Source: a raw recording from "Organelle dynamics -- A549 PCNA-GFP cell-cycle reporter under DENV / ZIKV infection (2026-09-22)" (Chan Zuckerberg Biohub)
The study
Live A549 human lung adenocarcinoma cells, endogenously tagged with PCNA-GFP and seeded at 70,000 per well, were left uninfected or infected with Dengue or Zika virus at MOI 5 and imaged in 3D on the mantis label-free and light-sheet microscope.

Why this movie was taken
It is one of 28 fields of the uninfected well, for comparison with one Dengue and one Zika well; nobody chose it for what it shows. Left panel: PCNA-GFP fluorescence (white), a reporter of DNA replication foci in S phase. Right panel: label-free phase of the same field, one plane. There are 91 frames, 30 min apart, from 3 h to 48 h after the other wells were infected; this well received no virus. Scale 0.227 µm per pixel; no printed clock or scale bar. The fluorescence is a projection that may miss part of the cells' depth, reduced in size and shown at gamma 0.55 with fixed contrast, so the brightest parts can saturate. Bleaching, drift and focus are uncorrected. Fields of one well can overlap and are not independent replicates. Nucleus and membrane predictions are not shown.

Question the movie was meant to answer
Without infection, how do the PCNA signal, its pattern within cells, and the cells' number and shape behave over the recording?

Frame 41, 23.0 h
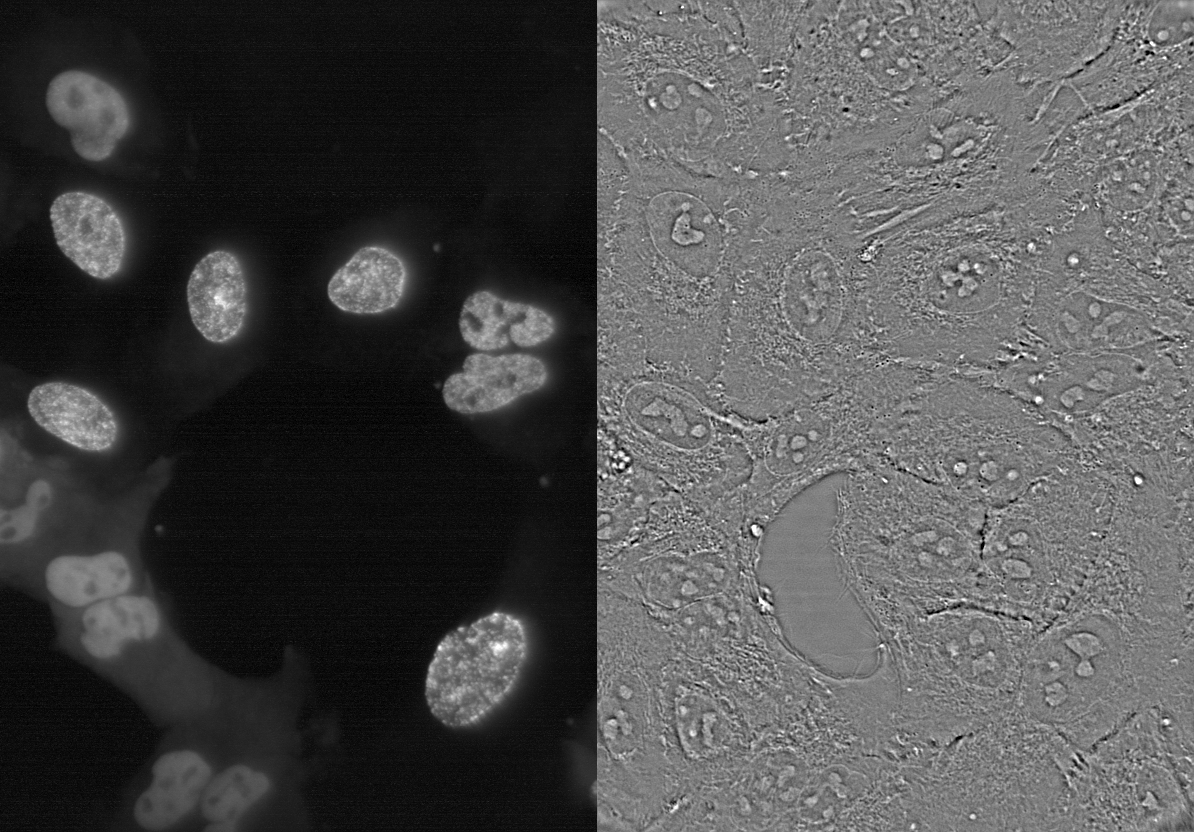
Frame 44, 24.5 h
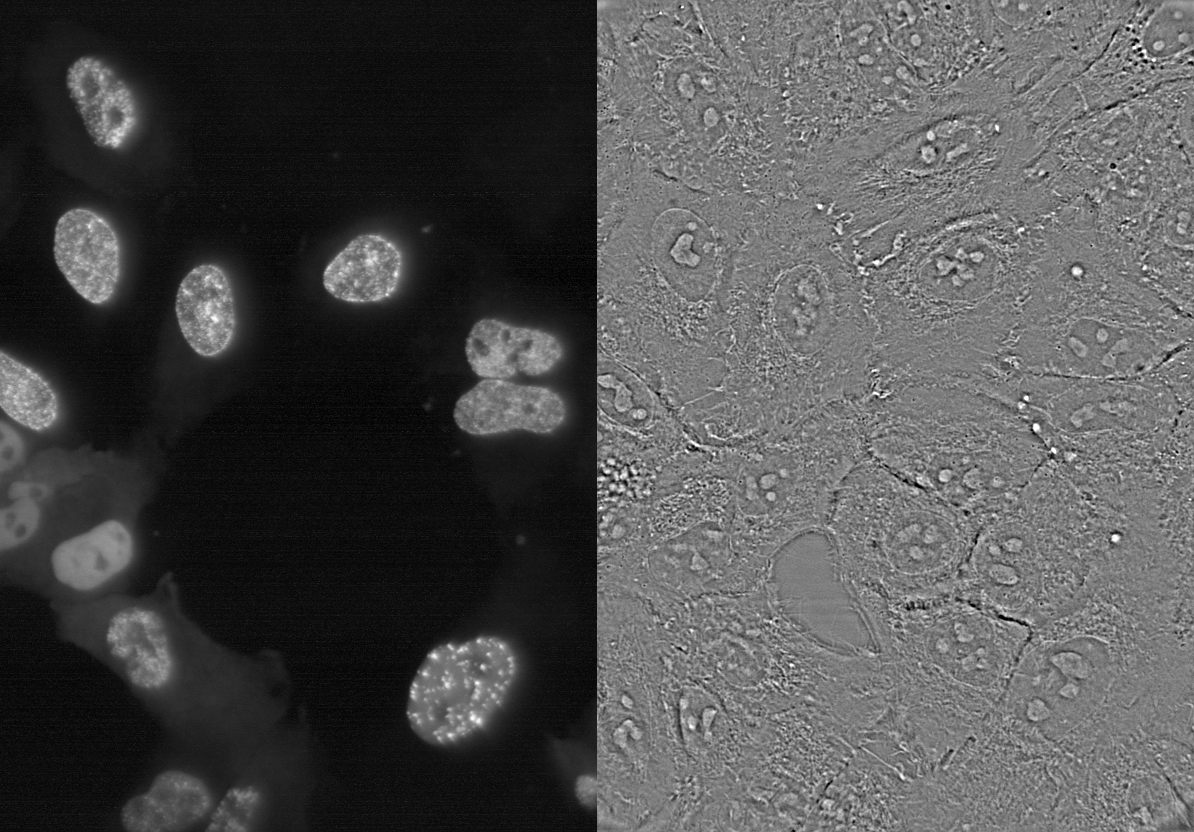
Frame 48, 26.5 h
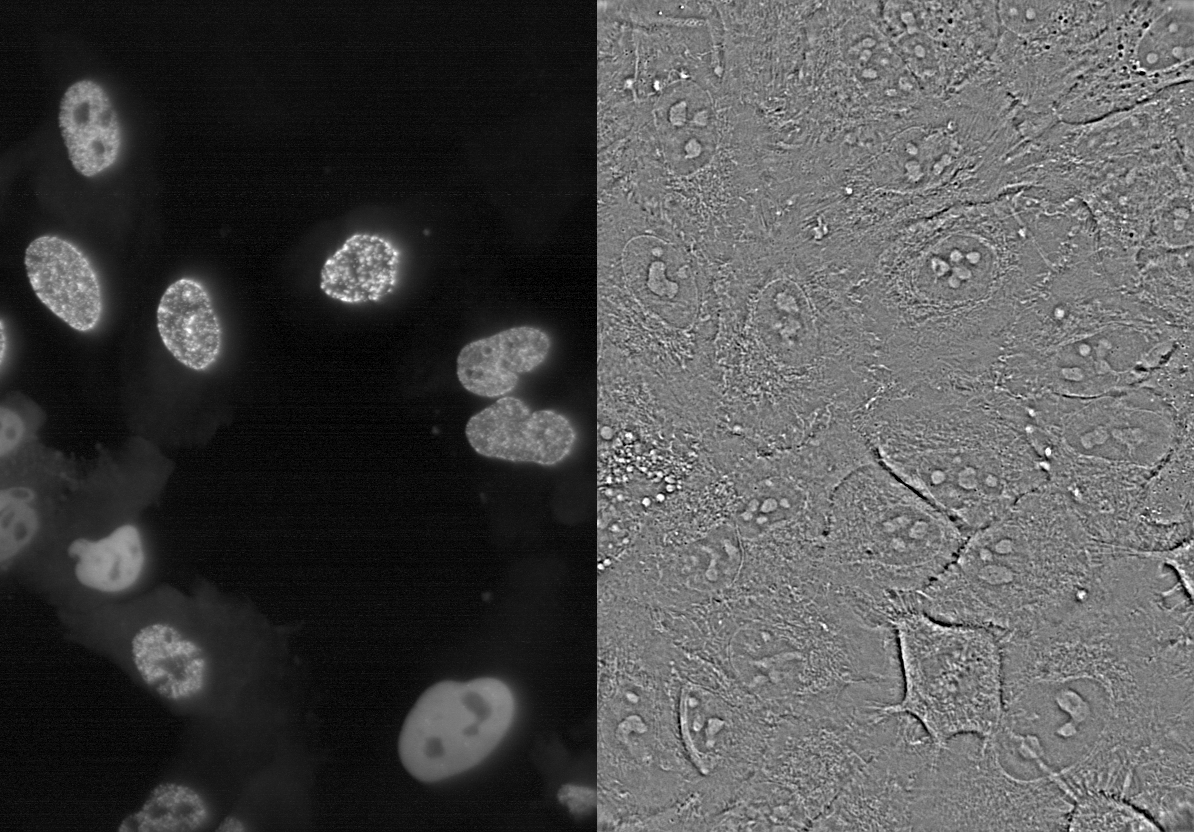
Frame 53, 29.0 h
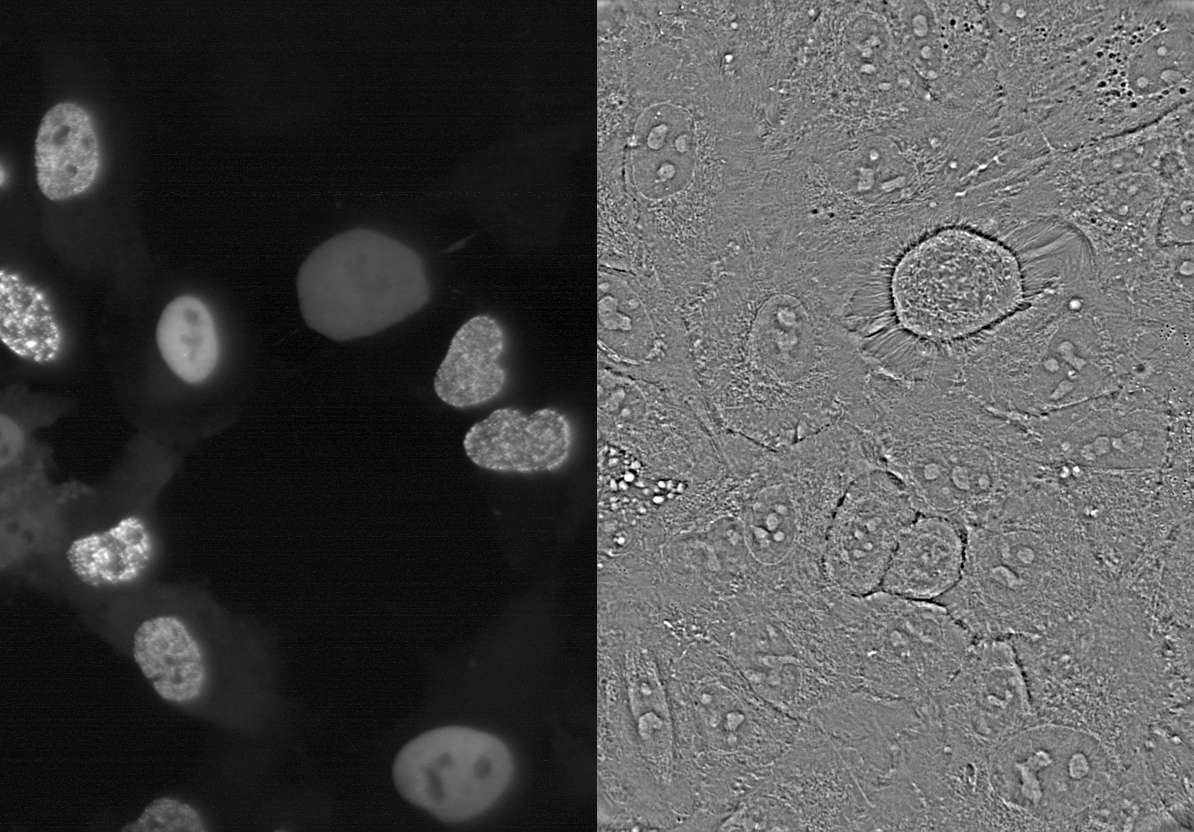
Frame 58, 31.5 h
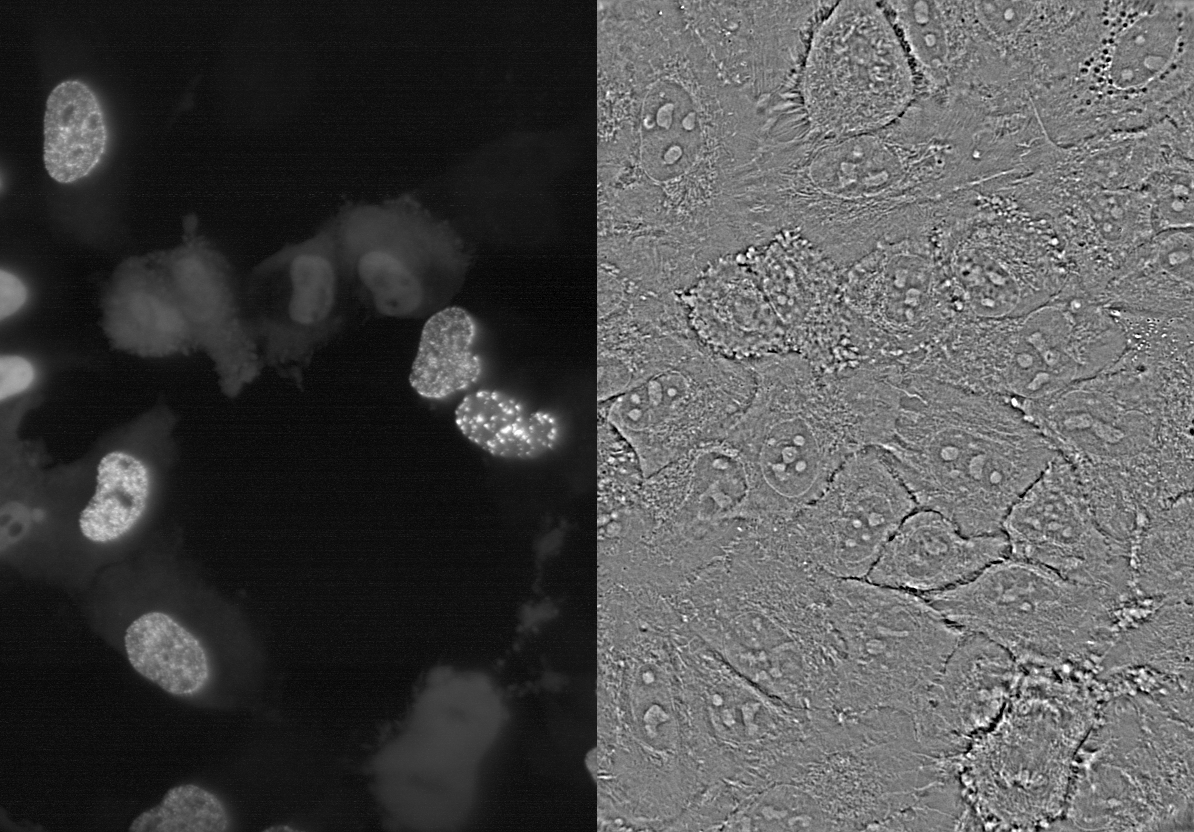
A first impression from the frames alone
The mother with a persistent bright PCNA patch and slower S phase gives two daughters that do not replicate; her sister's daughters both re-enter S. Seen: both sisters enter S by 11.5 h. From about 22 to 24.5 h only one has a bright central PCNA patch. She becomes smooth at about 29.0 h, with perhaps one tiny residual focus, about 1.5 h after her sister, and rounds about 1.5 h later. Her two daughters, born 31.0 h, are still smooth at 48.0 h (17 h). Her sister's daughters, born 29.5 h, enter S at about 38.0 and 41.5 h. Established: replication stress carried over from a mother can push daughters into p21-high quiescence with 53BP1 bodies. Inference: the patch may be a hard-to-replicate or late heterochromatin domain that left a shared memory in both daughters. This is one family, so chance is possible.

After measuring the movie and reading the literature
Bright replication patch and resting daughters: link unproven
In an uninfected lung-cancer culture, a cell with a temporary bright spot of DNA-copying machinery had two daughters that had not begun copying DNA 17 hours later, but only six families could be compared, they were not chosen blindly, and they do not show whether the spot matters.

Whether the patch matters cannot be told from these films: the blind test over many families was not possible, and no stress or quiescence reporter is present.

The cell facts are correct. Two sisters begin DNA replication together at 11.5 h. The left sister shows a bright central PCNA patch from about 22 to 25 h, up to 2.15 times the nuclear mean, the strongest of 46 scored S-phase tracks in five uninfected fields. It is transient, fading before the late-S foci. Because the image is a projection, stacked foci could contribute to its size and central position. She leaves S three frames after her sister (17.5 versus 16.0 h); both spend 1.5 h in G2 and both show tiny leftover foci. Her sister's daughters enter S after 8.5 and 11.5 h. Her own two remain smooth for 17 h, to the end of the film.

Six families could be read by eye. Three mothers had a visible patch: this one, a large neighbour and one in other3. All 5 of their followed daughters stayed smooth, for 16.5 to 27 h. Three mothers had no isolated patch: 4 of 6 daughters replicated, and the two in other2 showed no foci, one clearly followed for over 30 h and one less securely. The counts lean towards the first reader's idea. But two of the three patch families were examined because their daughters were smooth, patches were judged with fate known, and all fields share one well.

Three findings make coincidence the more likely reading. Prolonged non-replication occurred without an isolated patch in one family. Patch strength forms a continuous range, with milder bright regions in many top-ranked nuclei, as clustered heterochromatin replication would give (inference). Slow S is not a shared feature: the large neighbour's S took about 13.5 h, although her G2, about 6 h, was long.

Quiescence is not established. PCNA in the two daughters rises to or above the level at which their cousins entered S, whereas G0/G1 cells are reported to have the lowest PCNA. The measurement is noisy; a long G1 cut off by the end of filming is the simplest reading.

The nearest opened work already reports that about 21% of untreated A549 cells lower CDK2 after mitosis, and that sister G1 lengths correlate in RPE1 cells. Only the patch-to-daughter link would be new, and it needs blind scoring across all 28 fields with 53BP1, p21 or CDK2 reporters.

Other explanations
(a) Inherited replication stress giving p21-mediated quiescence, independent of the patch: about 17%. For: known in A549; both sisters share the fate; #17's long G2. Against: L's 1.5 h G2, rising PCNA in her daughters, no extra residual foci. Untested: no p21, CDK2 or 53BP1 reporter. (b) The patch is a hard-to-replicate block that itself delays both daughters: about 10%. For: 5 of 5 followed daughters in 3 post-hoc families. Against: the other2 family without an isolated patch; #17's short S; L's patch fades before her late foci; other5 #0 only if its diffuse score counts as a patch. (c) Crowding or time in culture alone: about 5%. L and R had G1 of 4.5 h and R's daughters 8.5-11.5 h, and the phase gap closes by about 26 h, but this does not separate L's daughters from R's adjacent ones. (d) Projection or focus hiding foci in the daughters: about 2%; neighbours in the same frames show sharp foci. (e) Lineage swap: about 1%; the four nuclei were followed at one-frame steps through f52-78, then every 2-3 frames.

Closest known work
Nearest opened: PMC11876327 (passages; Br J Cancer 2024): A549 mRuby-PCNA with a CDK2 reporter; about 21% spontaneously lower CDK2 after mitosis, p21-dependently, and low-dose aphidicolin raises arrest. Same cell line and phase readout; no PCNA patch in the passages read. PMC5364389 (passages; Nat Commun 2017): RPE1 with endogenous mRuby-PCNA and p21-GFP; mother S-phase events influence both daughters' G1, and sister G1 lengths correlate. Differs: measures p21/53BP1, no patch in the passages read. Left as new after these: only the possible patch-to-daughter link, which is untested here. Abstract only: PMC6423720, phase durations uncoupled in single human cells; PMC3447815, PCNA patterns define early, mid and late S; PMC9187705, centromeric regions replicate in mid-to-late S; PMC5751214, 53BP1 bodies in daughters follow damage in mothers. PMC5533606 (Arora 2017, seen only as a reference in a check, not opened): endogenous replication stress in mothers leads to daughter quiescence.

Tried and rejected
My first draft said the link was 'not supported' and used the big cell #17 as an example without a comparable patch. That was wrong: #17 shows a patch at f41-42, so its smooth daughter counts for the link. other5 #0 is no longer called a counterexample, because its frames show diffuse texture and small foci rather than one lasting patch. Automatic G1 lengths by texture threshold were unreliable for fragmented tracks and lobed nuclei, so no pooled G1 distribution or significance test is given. Left-edge cells born near f7 may stay smooth over 20 h but identity at the border is uncertain. Patch score also responds to texture, nuclear gradients and late foci, so ranks are approximate; some of the 46 tracks are relatives. Tests not run: blind scoring over all fields, infected wells, and p21, 53BP1 or CDK2 reporters. Projection: a 2D projection can stack separate foci into one patch or move a peripheral block to the centre, so patch size and position in depth are unknown; it cannot readily explain the daughters' lack of foci.

